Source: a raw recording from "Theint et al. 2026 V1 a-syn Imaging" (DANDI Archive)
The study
Thy1-jRGECO1a mice were injected in primary visual cortex (V1) with alpha-synuclein pre-formed fibrils, which seed aggregates in neurons, or a control solution, then imaged awake through a cranial window over the following months. It models the cortical pathology of Lewy body dementia.

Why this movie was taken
It is one of many recordings collected to compare spontaneous and visually evoked activity. Here the awake, head-fixed mouse faces a black screen, 3 months after injection; the file does not say which injection it got. The field is in upper layers of V1. Left: jRGECO1a fluorescence (shown in grey), which brightens in neurons and their processes when they fire; it does not report aggregates. Right: same field, dF/F against each pixel's 30th percentile in this clip, 0% black to +80% white; faint flickering grain is photon noise. The clip is a 59.6 s excerpt, 150 frames about 0.4 s apart, each averaging 4 raw frames (10 Hz), so fast events are blurred. Frames were rigidly aligned; motion in depth remains and bleaching is uncorrected. Pixels 1.1 µm; each panel about 410 µm wide; orientation may be rotated or mirrored.

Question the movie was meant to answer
What spontaneous activity do V1 neurons show at this time after injection, in which cells and when?

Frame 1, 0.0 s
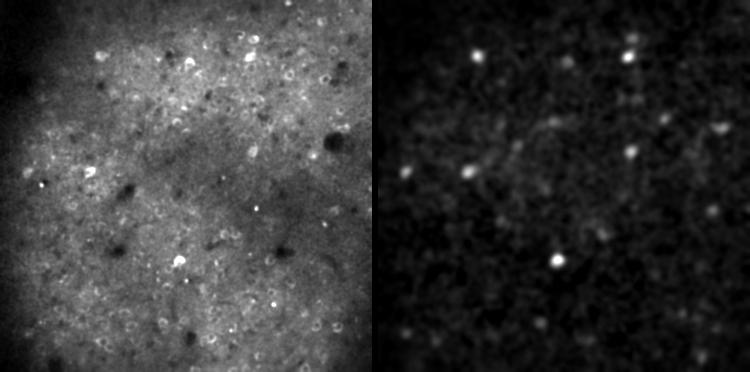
Neurons in upper V1, probably mostly layer 2/3 pyramidal cells, carry the calcium sensor jRGECO1a. When a cell spikes, voltage-gated channels let calcium in and the sensor brightens within tens of milliseconds. It then fades quickly as calcium is cleared: in V1 of other Thy1-jRGECO1a mice, imaged under anaesthesia, the signal halves in about 110–180 ms (PMC6181368). Many somata appear as rings because the sensor fills the cytoplasm and is largely kept out of the nucleus. The haze between them is neuropil, the mesh of dendrites and axons, and the dark round gaps are probably vessels.

With only a black screen to view, firing should arise mainly from recurrent cortical input and the animal's arousal and movement. In other work, healthy layer 2/3 fires sparsely. Seeded alpha-synuclein could disturb that balance, but this mouse's treatment is unknown.

The network is now sparsely active: about six scattered somata stand well above their own baselines, the strongest in the lower centre of the field, while most ringed neurons stay near baseline. The neuropil is raised by about 7%, so the clip probably opens during some shared input. A faint streak in the upper middle may be an active dendrite. Resting brightness is a poor guide to firing, since one bright soma near the top is barely raised. Several intense small puncta show no rise at all; they are probably sensor held in lysosomes, where jRGECO1a accumulates (PMC4846379, PMC6181368).

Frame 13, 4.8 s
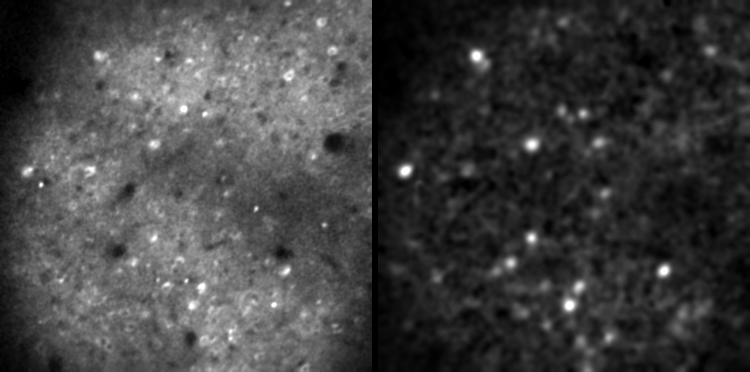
The network falls nearly silent, fires through a few single neurons, then recruits a large new group together. After the opening activity most active somata drop to near baseline within 0.8 s. The lower-centre cell takes about 2 s to fade, far longer than the sensor needs to clear, so it probably kept spiking. At 2.0–2.4 s a lower-left and a lower-right neuron fire strongly while most others stay quiet, and by 3.2 s the field is almost silent. Activity stays scattered, with no spreading front.

By 4.8 s about a dozen somata are bright at once and more are weakly raised. The neuropil jumps to about 13% above baseline over the whole field, suggesting shared input, perhaps a brief arousal or movement-related volley. Membership overlaps only partly: the upper-left and far-left neurons are active again, but the lower-centre cell stays quiet.

Slight smearing of cells from 4.4 s shows the brain was already moving as the volley built up. That fits a movement link, but smearing dims small structures and would not brighten selected somata, so the recruitment is probably real calcium entry.

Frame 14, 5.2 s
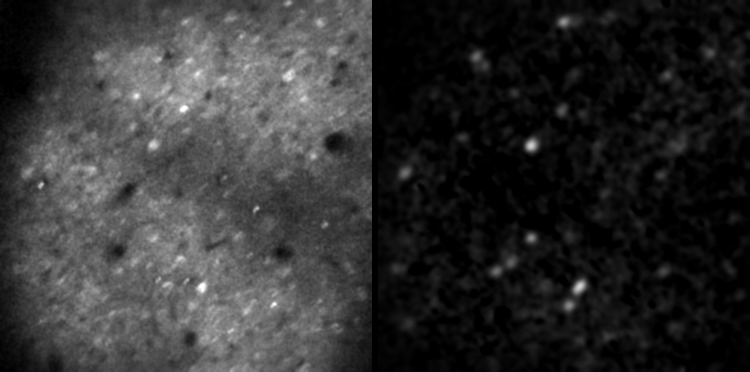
The shared volley ends almost as quickly as it appeared: within 0.4 s most recruited neurons dim and the neuropil falls from about 13% to 4% above baseline, as expected if common input stops and calcium is cleared. The fade is uneven. The right-hand and far-left somata lose most of their signal, while the upper-central cell and one of two neighbours in the lower field stay bright. Those two probably fired longer or later, since jRGECO1a should lose most of its signal in 0.4 s once spiking stops. One soma near the top that joined the volley weakly gains slightly as the others fade.

The brain moves most during this frame: puncta are hooked or doubled and somatic rings are smeared. Smearing spreads light out and lowers small bright structures, so it may deepen some of the somatic drops. The dimming is not too fast for the sensor, however, so it needs no change of imaging depth. The jolt began as the volley built up, which loosely supports a link to movement or arousal, although nothing here records behaviour and the order of cause and effect stays open.

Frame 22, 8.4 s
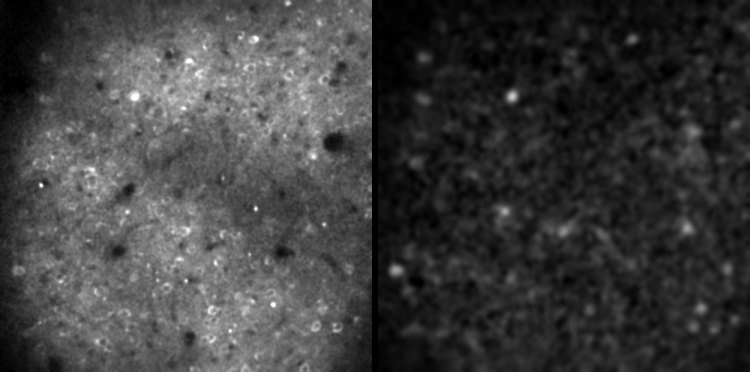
The network moves from firing in a few separate neurons to a field-wide rise in the neuropil. After the jolt, a previously quiet neuron in the lower right lights up at 5.6 s, drops to baseline at 6.0 s, then climbs again and reaches the display limit at 7.2 s before fading by 8.0 s. A single jRGECO1a transient lasts well under a second, so this cell probably fired in at least two episodes, the second a sustained train. At 7.2 s a small group on the left joins a lower-centre cell, including the far-left neuron from the 4.8 s volley, so some cells are recruited again within seconds.

The field is nearly silent at 8.0 s apart from faint left-side activity. Within 0.4 s the neuropil brightens almost everywhere, by about 12% and most in the lower field, yet only a few somata rise clearly. Oblique central streaks are probably active dendrites. This balance reverses the earlier volley and suggests widespread axonal and dendritic input, perhaps arousal-related, that drives few of these cells to spike strongly. Somatic rings and puncta stay sharp and the puncta keep their brightness, so movement probably adds little to the haze.

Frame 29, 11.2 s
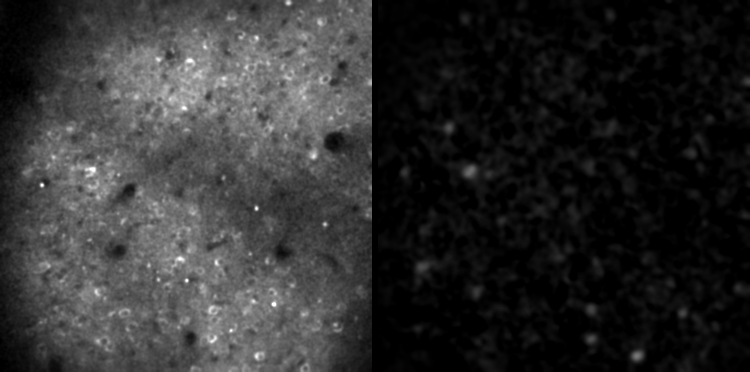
The widespread input persists while neurons fire in sequence, and only then does the network fall nearly silent. From 8.8 to 10.0 s the neuropil stays about 8–9% above baseline. A central neuron lights up strongly at 8.8 s, right beside an oblique streak seen at 8.4 s, so the streak may be one of its dendrites. The upper-left neuron stays bright until 9.2 s, probably through repeated spiking, then fades as its immediate neighbour rises. One of two adjacent lower-right neurons climbs to a peak at 9.6 s, and from 10.0 s the strongest activity has passed to two left-side neurons, with several lower neurons beside them by 10.4 s. These handovers have no steady direction, so a travelling wave is unlikely.

More cells become active at 9.2–10.0 s than at the start of the neuropil rise. Sustained subthreshold drive that brings different cells to threshold in turn would explain this, though a causal link is unproven.

The neuropil dips at 10.4 s, rises again at 10.8 s and is nearly gone by 11.2 s, leaving a few dim somata. The central cell's loss between 9.2 and 9.6 s is steep but within the sensor's normal decay, so its firing simply stopped.

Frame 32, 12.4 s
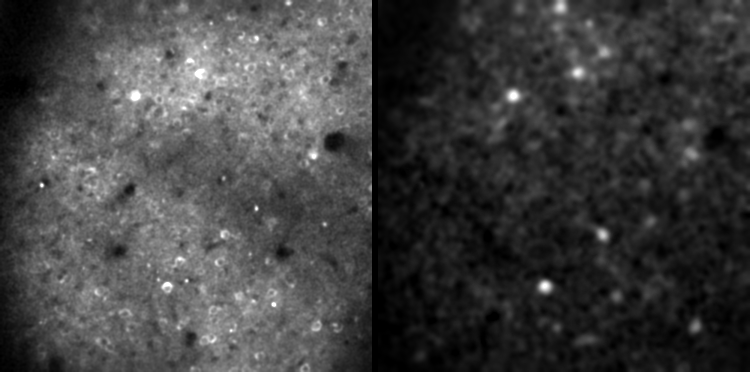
The network drops almost to silence by 11.6 s, then recruits a new group of neurons together with the neuropil. At 12.0 s a handful of scattered somata rise modestly and the upper-field neuropil starts to lift. By 12.4 s two of these early cells, in the upper left-centre and lower centre, are among the brightest, joined by others near the top and centre. This build-up over two frames suggests continued or accelerating spiking. Near the large right-hand vessel the signal passes to an adjacent cell, and the left-side neurons active at 11.2 s stay quiet, so membership changes again.

The neuropil rises field-wide at 12.4 s, nearly twice as much in the upper field as in the lower (about 16% against 9%), so the shared input is broad but favours one side. Somata and neuropil now rise together, as at 4.8 s, probably reflecting shared input plus local spiking. Group events recur irregularly, seconds apart. Vessels stay dark and small puncta change little, arguing against a focus or brightness change as the source of the rise.

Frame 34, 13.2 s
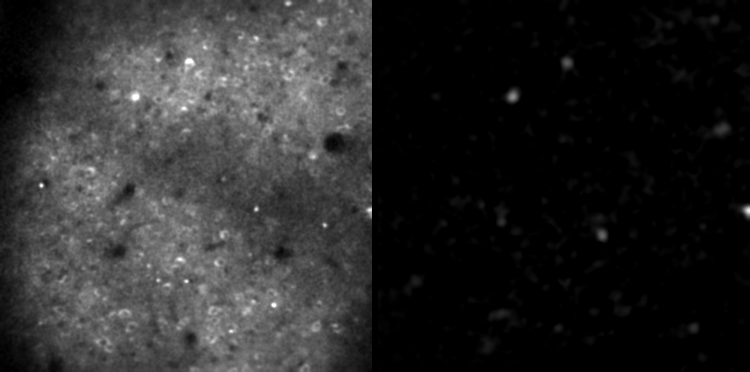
The shared volley breaks up and the network falls nearly silent, but the neurons drop out at different times. The neuropil subsides in two steps and by 13.2 s lies at or below its usual quiet level, as expected once widespread input stops. The lower-centre cell, among the brightest at 12.4 s, is almost gone by 12.8 s: a quick loss, but one jRGECO1a can follow if the cell simply stops firing. The central neuron instead peaks then, and the upper left-centre cell stays bright before both fade by 13.2 s, so these two probably kept spiking longer. Near the top, activity passes to an immediately adjacent soma, and a small left-centre pair rises only briefly. As the rest go quiet, a neuron at the right edge lights up strongly, apparently firing independently of the volley.

At 13.2 s several puncta dim slightly and some thin vessel outlines change, which suggests a small movement in depth. The same cell bodies stay in view, so this may exaggerate the silence but does not account for the staggered loss of activity that began before it.

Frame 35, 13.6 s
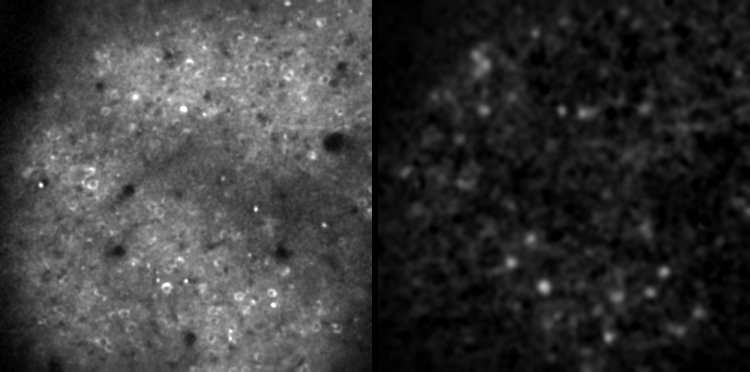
The network rebounds from near silence: within 0.4 s about a dozen scattered somata brighten and the neuropil returns to about 8% above baseline across the field. Most recruits lie in the lower field. The strongest is the same lower-centre neuron that helped lead the 12.4 s volley and had fallen silent at 13.2 s, so it is recruited again after about a second, and a small cluster brightens at the upper left. The mixture suggests another round of shared input with local spiking, beginning before the previous quiet has lasted a second. The central cell, which outlasted the last volley, fades and does not rejoin.

Puncta regain their brightness and an oblique dark band, perhaps a vessel, becomes clearer, so a small return in depth may add to the rebound. It cannot explain the choice of cells, because most neighbouring somata keep the same brightness.

The right-edge neuron falls to a fraction of its peak in one frame. The sensor decays that fast when firing stops, so a brief burst remains the simplest account of its signal.

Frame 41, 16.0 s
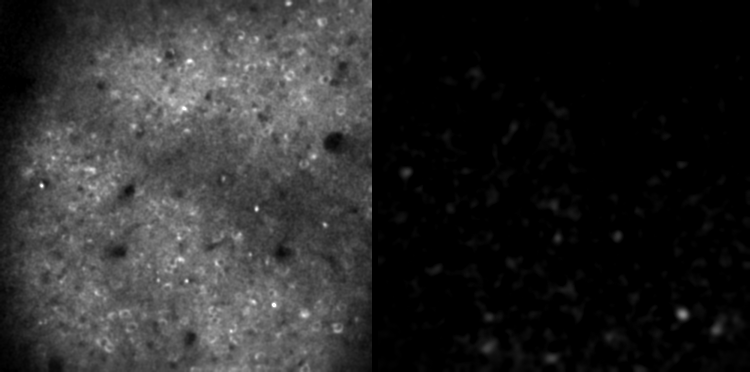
The network builds the rebound into a larger group event, then falls below baseline. At 14.0 s a lower-left neuron and one near the upper right light up while the earlier leader fades. By 14.4 s more than a dozen scattered somata are bright, including a cluster near the top and a lower-centre cell. The neuropil holds steady at about 7–8% while they join, so local spiking or input to selected cells probably dominates over a rising field-wide drive.

Many recruits dim by 14.8 s, but a lower-right neuron brightens then, the lower-left neuron lasts about 0.8 s, and one at the bottom edge stays bright through 15.6 s, suggesting repeated spiking. Cells smear at 14.8 s, so the brain moves soon after the event's peak, again loosely linking group activity to movement. A lower-right member of the 14.4 s group brightens again at 15.6 s and is the strongest cell left at 16.0 s.

The neuropil remains raised low in the field at 15.2 s, then drops abruptly, most deeply in the upper field by 16.0 s. Withdrawal of shared input fits. This quiet is no deeper than the one at 3.2 s.

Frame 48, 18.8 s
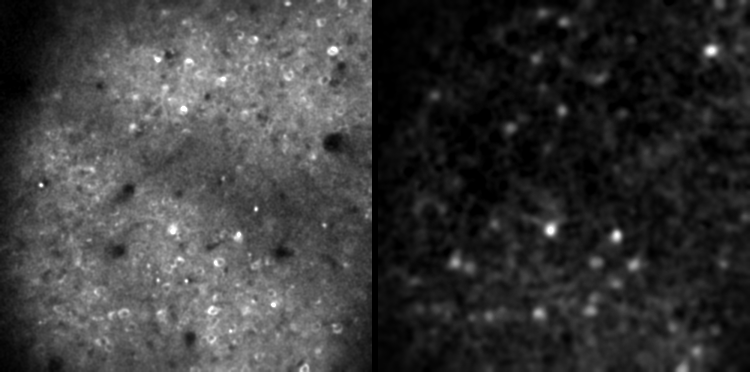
The network climbs out of its quiet in stages, from isolated firing to a new group event. The lower-right neuron left active at 16.0 s lasts through 16.4 s and fades by 16.8 s. A neuron beside the large right-hand vessel fires strongly from 17.2 s, while the neuropil is still below baseline, and a far-left neuron joins at 17.6 s as the neuropil recovers. A lower-left pair peaks at 18.0 s. Such separate firing does not need a field-wide drive.

A neuron just right of lower centre then brightens from 18.0 s and stays strong through 18.8 s, suggesting repeated spiking. A faint process leads from its soma at 18.4 s, probably a dendrite carrying calcium. At 18.8 s another neuron to its left and an upper-right neuron jump to high signal and over a dozen others rise. The lower-field neuropil lifts about twice as much as the upper, consistent with shared input joining local spiking. The early cell need not have triggered this.

A central soma active at 18.4 s fades within one frame while the puncta hold steady, as expected when a brief burst ends.

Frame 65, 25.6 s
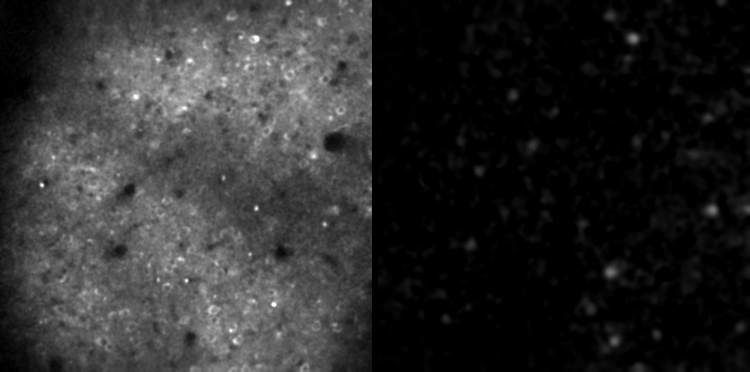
The network hands activity from one small group to another, then settles back to baseline. At 19.6 s an upper-right neuron fires strongly, and at 20.0 s a neighbour reaches the display limit within a wider event of over a dozen somata. The two stay active through 20.8 s, trading places as the brighter cell, so they probably share local input but spike at different moments.

From 20.8 to 22.4 s scattered single neurons dominate. A lower-right cell fires hard at 22.4–22.8 s. One upper left-centre neuron flickers on and off from 20.0 to 21.6 s, stays raised from 22.0 to 24.4 s and peaks at 22.8 s, far longer than one jRGECO1a transient, so it probably fired repeatedly. A streak below it at 22.4 s may be a dendrite. At 23.2 s a close neighbour peaks beside it while most of the field is quiet, favouring local drive or selective input.

By 24.4 s the neuropil rises broadly, to about 11%, with about a dozen modest somatic signals. It then subsides over more than a second to baseline at 25.6 s, while a right-hand and a lower neuron fire strongly at 25.2 s, so spiking outlasts the shared input.

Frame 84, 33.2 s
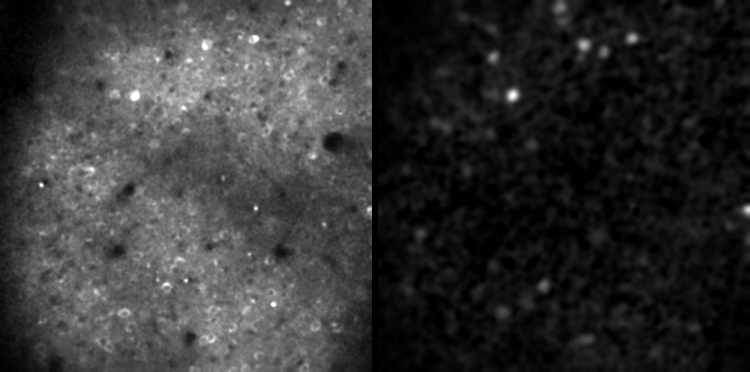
The network falls into a deep quiet broken by isolated firing, then recruits upper-field neurons together with the neuropil. A neuron right of lower centre is raised at 25.6 and 26.8 s. From 27.2 to 28.4 s the neuropil stays about 4–5% below baseline. Even so, a lower-field neuron fires from 27.6 s and another, right of centre, lights up strongly at 28.0 s; both are still active at 28.8 s. These cells evidently need no field-wide drive, so selective synaptic input is more likely.

By 29.6 s the neuropil has recovered and two adjacent lower-right neurons are raised. One peaks near the display limit at 30.0 s; by 30.8 s only its neighbour remains. At 32.0 s an upper-central neuron, modestly active at 26.8 s but quiet since, exceeds the +80% display limit with most of the field calm, suggesting a high-frequency burst. It fades over the next 0.8 s.

Activity then shifts to an upper-left neuron from 32.8 s and a cluster near the top as the neuropil lifts broadly at 33.2 s, again suggesting shared input. The right-edge cell flashes at 26.4–26.8, 30.8 and 32.8–33.2 s. Several flashes span two frames and nearby structures do not move with them, so intermittent firing is more likely than motion.

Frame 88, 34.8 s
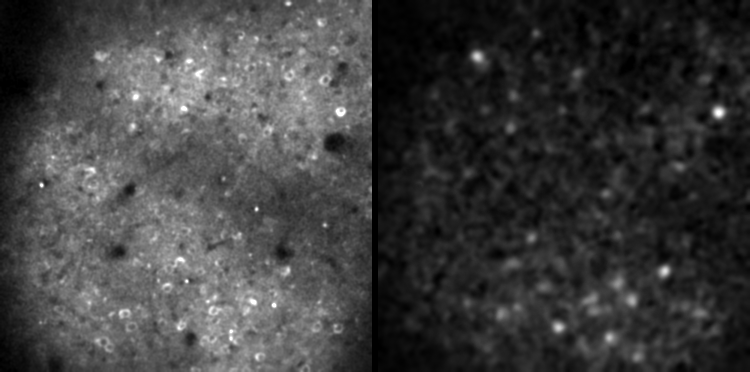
The network drops into brief quiet, fires through one strong neuron, then recruits a new group low in the field. At 33.6 s the neuropil falls back to baseline and most upper-field neurons fade, consistent with shared input being withdrawn. A lower-field neuron beside a vessel brightens anyway, reaches the +80% limit at 34.0 and 34.4 s, and dims by 34.8 s. It is the same cell that fired through the quiet around 28 s, so it bursts repeatedly without strong surrounding activity, probably through selective input. A left-of-centre cell flares only at 34.0 s.

A few lower-right somata rise at 34.4 s as the neuropil lifts slightly there. By 34.8 s the neuropil is raised broadly, still most in the lower field (about 14% against 9% in the upper), with about ten modestly active somata there, an upper-left neuron, and a strong one beside the large right-hand vessel. Shared input now seems to favour the opposite side from 33.2 s; the burst need not have triggered it. Puncta and upper-right somatic rings also brighten a little, so a slight depth shift may add to the last rise.

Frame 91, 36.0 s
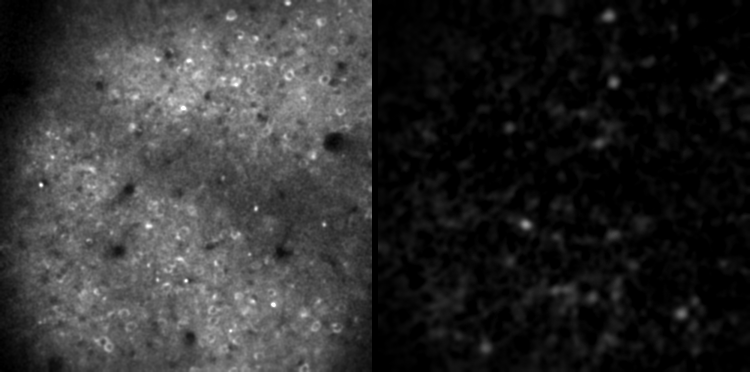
The lower-field group event fades within 0.4 s, rebounds, then subsides, while the brain moves. At 35.2 s the neuropil falls by more than half and nearly all recruited somata drop, a loss jRGECO1a can follow if firing stops, although the cells are also smeared obliquely. At 35.6 s the neuropil lifts again to its earlier level, most in the lower field, while the puncta hold steady, so this is probably a second round of shared input, joined by an upper-left cluster and two upper-central neurons. Oblique streaks in the lower field run along the smear, which is still present, so they may be blurred cells rather than dendrites.

By 36.0 s the image is sharp again and the neuropil is close to baseline, leaving mainly a left-of-centre neuron, a lower-right one and a few near the top. The topmost soma brightens at 35.2 and 36.0 s and is weaker between, probably by firing twice.

The recurring overlap of group events with movement smear supports a movement or arousal link, but nothing here records behaviour. Small depth shifts may accompany the jolt, so individual somatic changes at 35.2–35.6 s are uncertain.

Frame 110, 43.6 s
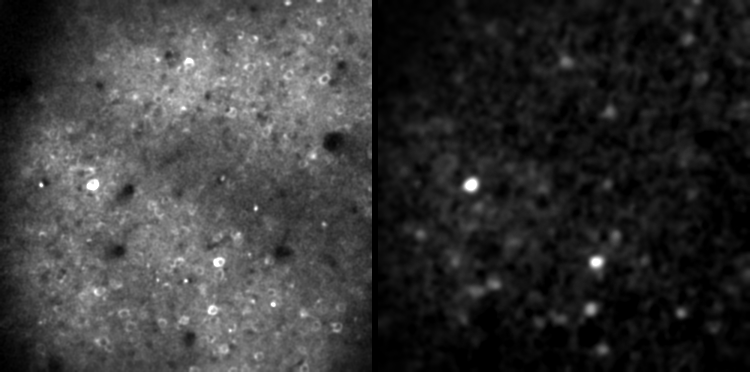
The network moves from sparse firing through near silence to a group event, then strong bursts in a few neurons. At 36.8 s a lower-right and an upper-right neuron fire as the lower-field neuropil lifts; by 37.6–38.0 s activity has passed to the upper left. At 38.8 s almost everything stops and the neuropil falls nearly 5% below baseline. The network then restarts with two right-side cells at 39.2 s and scattered neurons at 39.6–40.4 s. From 41.2 s somata join together, peaking at 41.6 s with over a dozen active and the neuropil about 10% up, suggesting shared input.

By 42.4 s most have faded, but a lower-left and a lower-centre neuron stay bright while the surrounding neuropil is quiet, favouring selective drive. A left-side neuron beside a vessel then climbs from 42.8 s to the +80% limit at 43.2–43.6 s, joined at 43.6 s by another lower-centre neuron, probably through spike bursts. The earlier lower-centre cell is dimmer but still raised. Neuropil lifts mildly, most around the left-side neuron.

The topmost soma brightens at 37.2 s and again at 41.2–42.4 s. Neighbouring rings keep their brightness, so it is probably firing as a member of the 41.6 s group.

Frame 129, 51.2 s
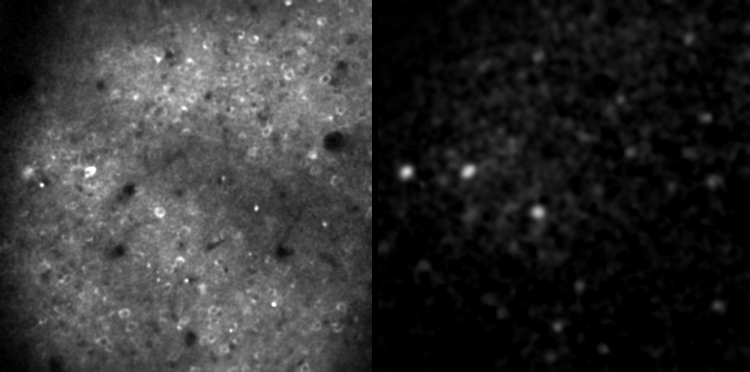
Firing passes from the two bursting neurons through a series of mostly different cells, ending in a selective left-side group. The lower-centre burst fades by 44.0 s, while the left-side neuron fires again to near the limit at 44.4 s and is quiet by 44.8 s. An upper-right neuron bursts at 44.4–44.8 s. The network sinks to about 4% below baseline at 45.6 s, with one lower-right neuron active, then recruits several left-side cells at 46.0–46.4 s, led by the far-left neuron. A strong lower-left neuron fires at 46.8–47.2 s as the rest quieten, again favouring selective input over a field-wide drive.

At 48.4 s a separate lower-right pair fires as an upper-right cell brightens; that upper-right cell is strong again at 49.2 s, when the neuropil is near baseline. The neuropil recovers broadly by 50.0 s, yet only one upper-central neuron stands out, so widespread synaptic input need not make many cells spike. By 51.2 s three left-side neurons are strong, with neuropil raised most around them and near baseline in the lower right, suggesting local shared input. One lies beside the 43.6 s burster but is a separate cell. The far-left neuron, active at 46.0–47.2 s and quieter between, is recruited repeatedly.

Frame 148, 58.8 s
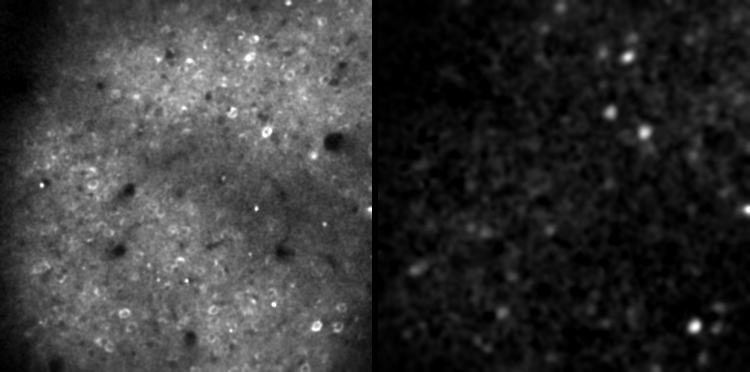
The network follows its left-side event with a broad input, sinks into a long quiet, then recruits a different group. By 52.4 s two of the three left-side neurons have faded and the neuropil is raised almost everywhere, yet only an upper-central neuron, a central-right one and one near the bottom edge fire clearly. The far-left neuron dips, then fires strongly again at 54.0 s as the field quietens.

From 54.4 to 57.6 s the neuropil lies mostly at or below baseline, and at 56.4 s reaches the clip's lowest level so far, about 6% below. Puncta lose less than this, so the withdrawal of input is probably real. Isolated cells still fire: a lower-right neuron flares at 55.6 s, and an upper left-centre neuron is raised from 54.8 to 56.0 s, falls silent by 57.2 s and fires again at 57.6–58.0 s. Neither needs a field-wide drive.

At 57.6 s an oblique upper streak, probably a dendrite, lights up. A small group is active at 58.0 s. At 58.8 s the neuropil rises broadly with three upper right-of-centre neurons and a lower-right neuron that was weakly active at 56.4 s, suggesting renewed shared input. The right-edge cell brightens with them, probably through firing.

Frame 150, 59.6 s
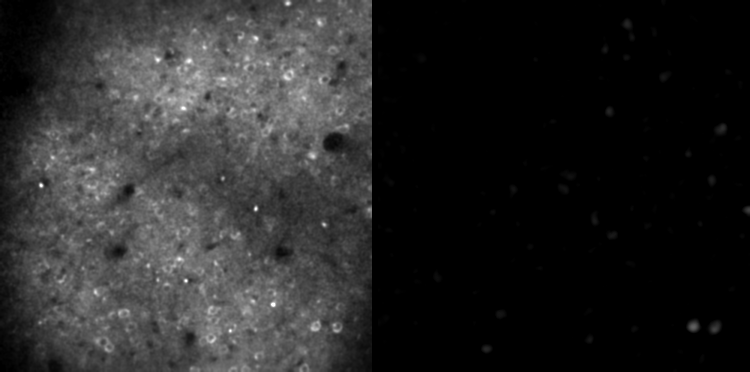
The renewed group event breaks up, and firing passes from the upper to the lower field before nearly all signal disappears. By 59.2 s the upper-field neuropil subsides. One of the three upper neurons is lost and the other two dim, while two adjacent lower-left neurons and several other lower somata rise, suggesting that drive persists or restarts there. The lower-right neuron stays strong as its right-hand neighbour brightens, so this pair probably kept spiking as the broader input waned.

At 59.6 s the neuropil falls about 5% below baseline across the field and only that pair remains clearly raised. The sensor can lose most of its signal in 0.4 s, and puncta dim far less than the neuropil, so a real end to shared input is the simplest reading. A slight depth shift may exaggerate it. The right-edge cell fades over the same two frames, as a brief burst would.

Across the minute, activity is intermittent: changing small groups, single-cell bursts and irregular broad inputs, with near silence recurring every few seconds. Without the treatment identity or a control, none of this can be attributed to alpha-synuclein.

